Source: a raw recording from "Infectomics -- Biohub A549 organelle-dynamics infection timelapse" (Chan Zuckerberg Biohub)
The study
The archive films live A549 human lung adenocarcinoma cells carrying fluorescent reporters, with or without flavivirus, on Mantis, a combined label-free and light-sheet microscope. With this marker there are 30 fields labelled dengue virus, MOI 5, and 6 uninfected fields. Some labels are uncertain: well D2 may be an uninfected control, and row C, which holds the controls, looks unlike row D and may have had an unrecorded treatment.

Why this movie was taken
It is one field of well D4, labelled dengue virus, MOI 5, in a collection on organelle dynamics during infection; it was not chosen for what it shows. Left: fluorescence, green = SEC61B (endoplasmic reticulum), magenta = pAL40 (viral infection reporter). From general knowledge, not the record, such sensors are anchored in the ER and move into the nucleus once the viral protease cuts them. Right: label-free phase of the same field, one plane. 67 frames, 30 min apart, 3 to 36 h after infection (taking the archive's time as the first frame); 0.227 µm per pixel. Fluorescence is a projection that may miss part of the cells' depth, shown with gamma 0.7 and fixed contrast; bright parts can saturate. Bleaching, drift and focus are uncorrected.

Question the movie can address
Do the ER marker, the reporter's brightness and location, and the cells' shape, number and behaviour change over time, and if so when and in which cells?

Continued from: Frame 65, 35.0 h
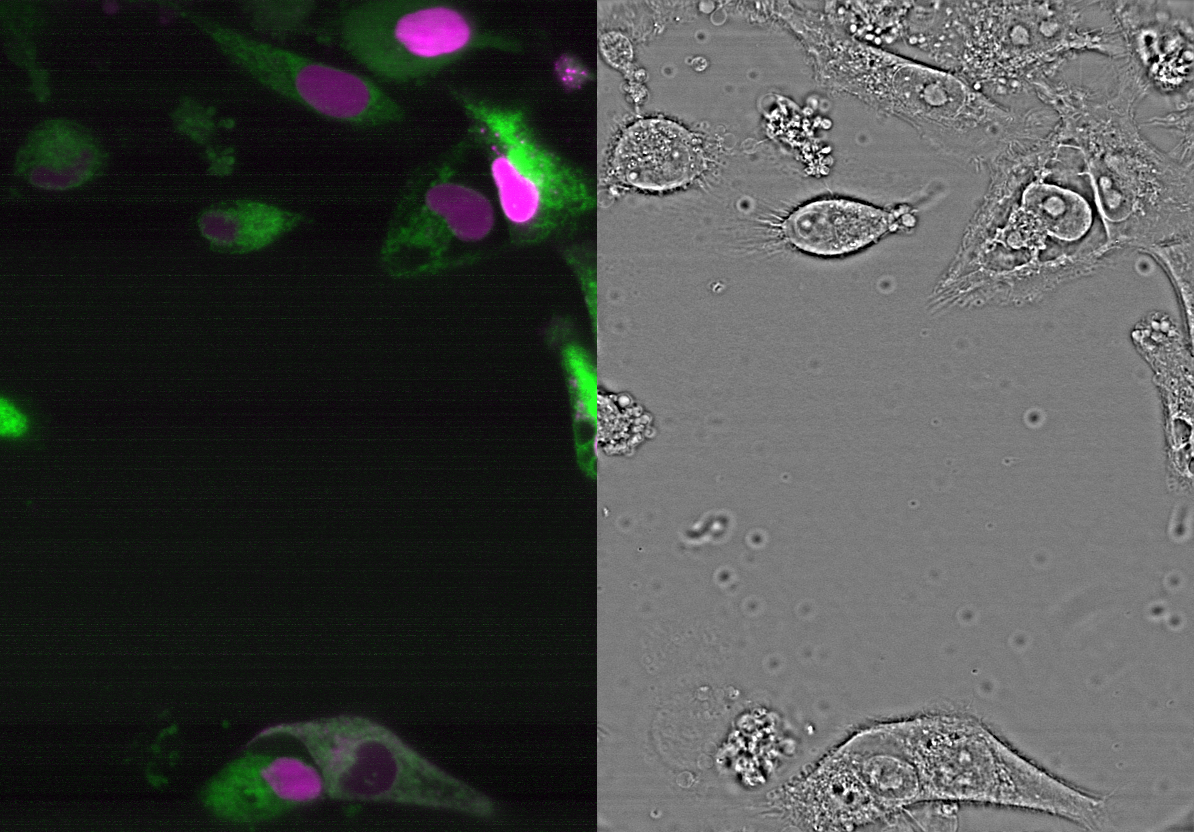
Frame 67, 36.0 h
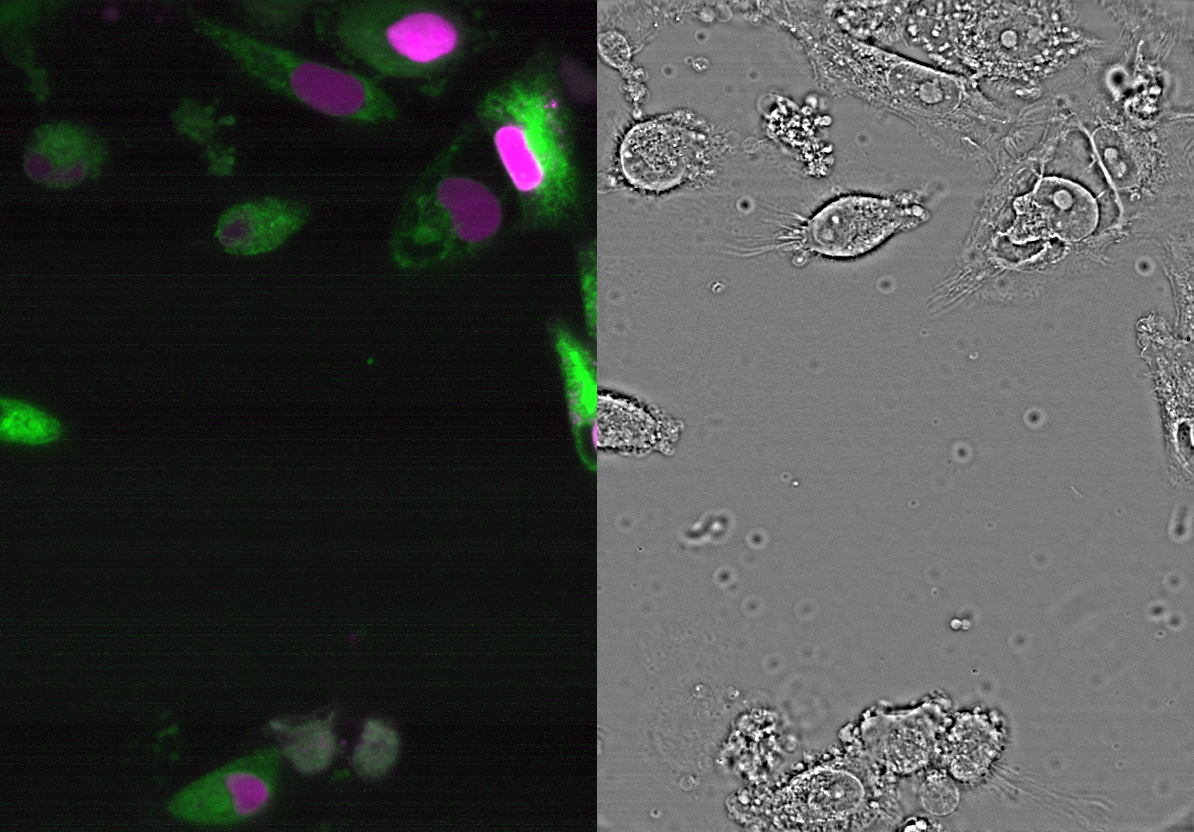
The lower-right cell divides without ever having activated its reporter. By 35.5 h it is a sphere on retraction fibres, with SEC61B excluded from a central band that matches a chromosome plate in phase, and by 36 h two blebbing daughters lie apart. Their weak pAL40 stays mixed with SEC61B rather than gathering in nuclei, unlike the activated daughters that refilled within 30 minutes. This fits uncut, membrane-held reporter, though nuclear reassembly may simply be incomplete. The activated cell beside them blebs at its margin but keeps its nuclear pAL40.

The left-edge SEC61B-rich cluster lengthens into a smoother, tapered body, so it is probably a living cell that was blebbing rather than debris. The pear-shaped brilliant nucleus becomes a short rod, again reversible, while the vacuolated daughter keeps its indented nucleus and its large clear spaces. The left daughters hold only weak nuclear pAL40. The movie thus ends with strongly activated, weakly activated and unactivated cells together; each kind has divided, and two clearly activated cells have died.

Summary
SEC61B marks the ER and nuclear envelope. pAL40 is held on the ER until viral protease frees a fragment that enters the nucleus; a similar published dengue sensor enters nuclei from about 8 h [PMC9640912]. At 3 h, pAL40 was mostly cytoplasmic and nuclei were dim. Nuclear pAL40 then rose cell by cell: in the SEC61B-rich upper cell from about 7.5 h to 11 h, the pAL40-rich upper cell from about 9 h, and the vacuolated lower-left cell over 13–15 h. The surviving left cell shifted weakly: its nucleus never brightened, but its cytoplasm lost most pAL40, taking the nuclear-to-cytoplasmic ratio from about 0.5 at 3 h to 2.5 at 21 h and about 3 in its daughters. Only the lower-right cell, near 0.5 until it divided, clearly stayed unactivated.

Activation did not stop the cell cycle. The SEC61B-rich cell divided at 12–13 h, and both daughters refilled their nuclei with pAL40 within 30 minutes; the left cell divided at 24–24.5 h and the lower-right cell at 35.5–36 h. A cell without clear activation died from 11 h, and activated cells died at 21.5–22 h and 30–31 h. The ER stayed continuous in most living cells, gathering and spreading as they changed shape. One activated daughter vacuolated heavily from 26 h; its vacuoles merged into a few large spaces by 32 h and remained at 36 h.

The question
The movie answers this partly. Reporter location clearly changes in some cells: compare 3 h with 13 h for the upper cells, and 13 h with 21 h for the lower-left cell. In another infected field (well D3) about half the measured nuclei exceeded their cytoplasm by 9 h and most did after 12 h. In an uninfected C2 field, and in a D2 field that may be uninfected, the ratio stayed near 0.4 throughout, apart from rare outliers, so nuclear entry goes with infection. Row C may have had another treatment, and D2's label is doubtful. ER form differs too: activated cells here and in D3 more often hold compact ER on one side of the nucleus, although it loosens and re-forms and the lower-left cell lacks it. Brightness alone is weaker evidence, because both markers also dim in the fields without activation. Division, death and movement across the field edge prevent any net count of infection's effect. With no independent viral marker, the movie cannot prove that dengue caused the vacuoles or deaths.

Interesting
1. Responses are graded: strong in the upper cells, weak in the left lineage, absent in the lower-right cell. The pattern is fairly certain, its cause unknown; the left lineage may have little protease or make little new reporter, and the lower-right cell may have escaped infection or blocked replication. Staining for NS3 and double-stranded RNA after imaging, matched to these tracks, would separate the options.

2. One activated daughter fills with vacuoles within hours, and they fuse into spaces some 25 µm long while the cell stays alive and its sister is largely spared. The course is clear, but membrane origin is not: swollen endolysosomes, macropinosomes or dilated ER are possible. Honeycomb vacuoles also appear late in the other infected field and were not seen in the two comparison fields at the times checked. LAMP1, dextran uptake and a luminal ER marker would test this.

3. Nuclei deform and recover. The upper left daughter's nucleus re-forms whole after division, is a dumbbell from 26 h and is one curved body again by 30 h; the activated lower daughter's nucleus pinches and rounds within an hour. Mechanical squeezing by ER, vacuoles or neighbours is the likeliest cause, with moderate confidence. Lamin and histone reporters imaged in depth, in infected and uninfected cells, would show whether infection softens the nucleus.

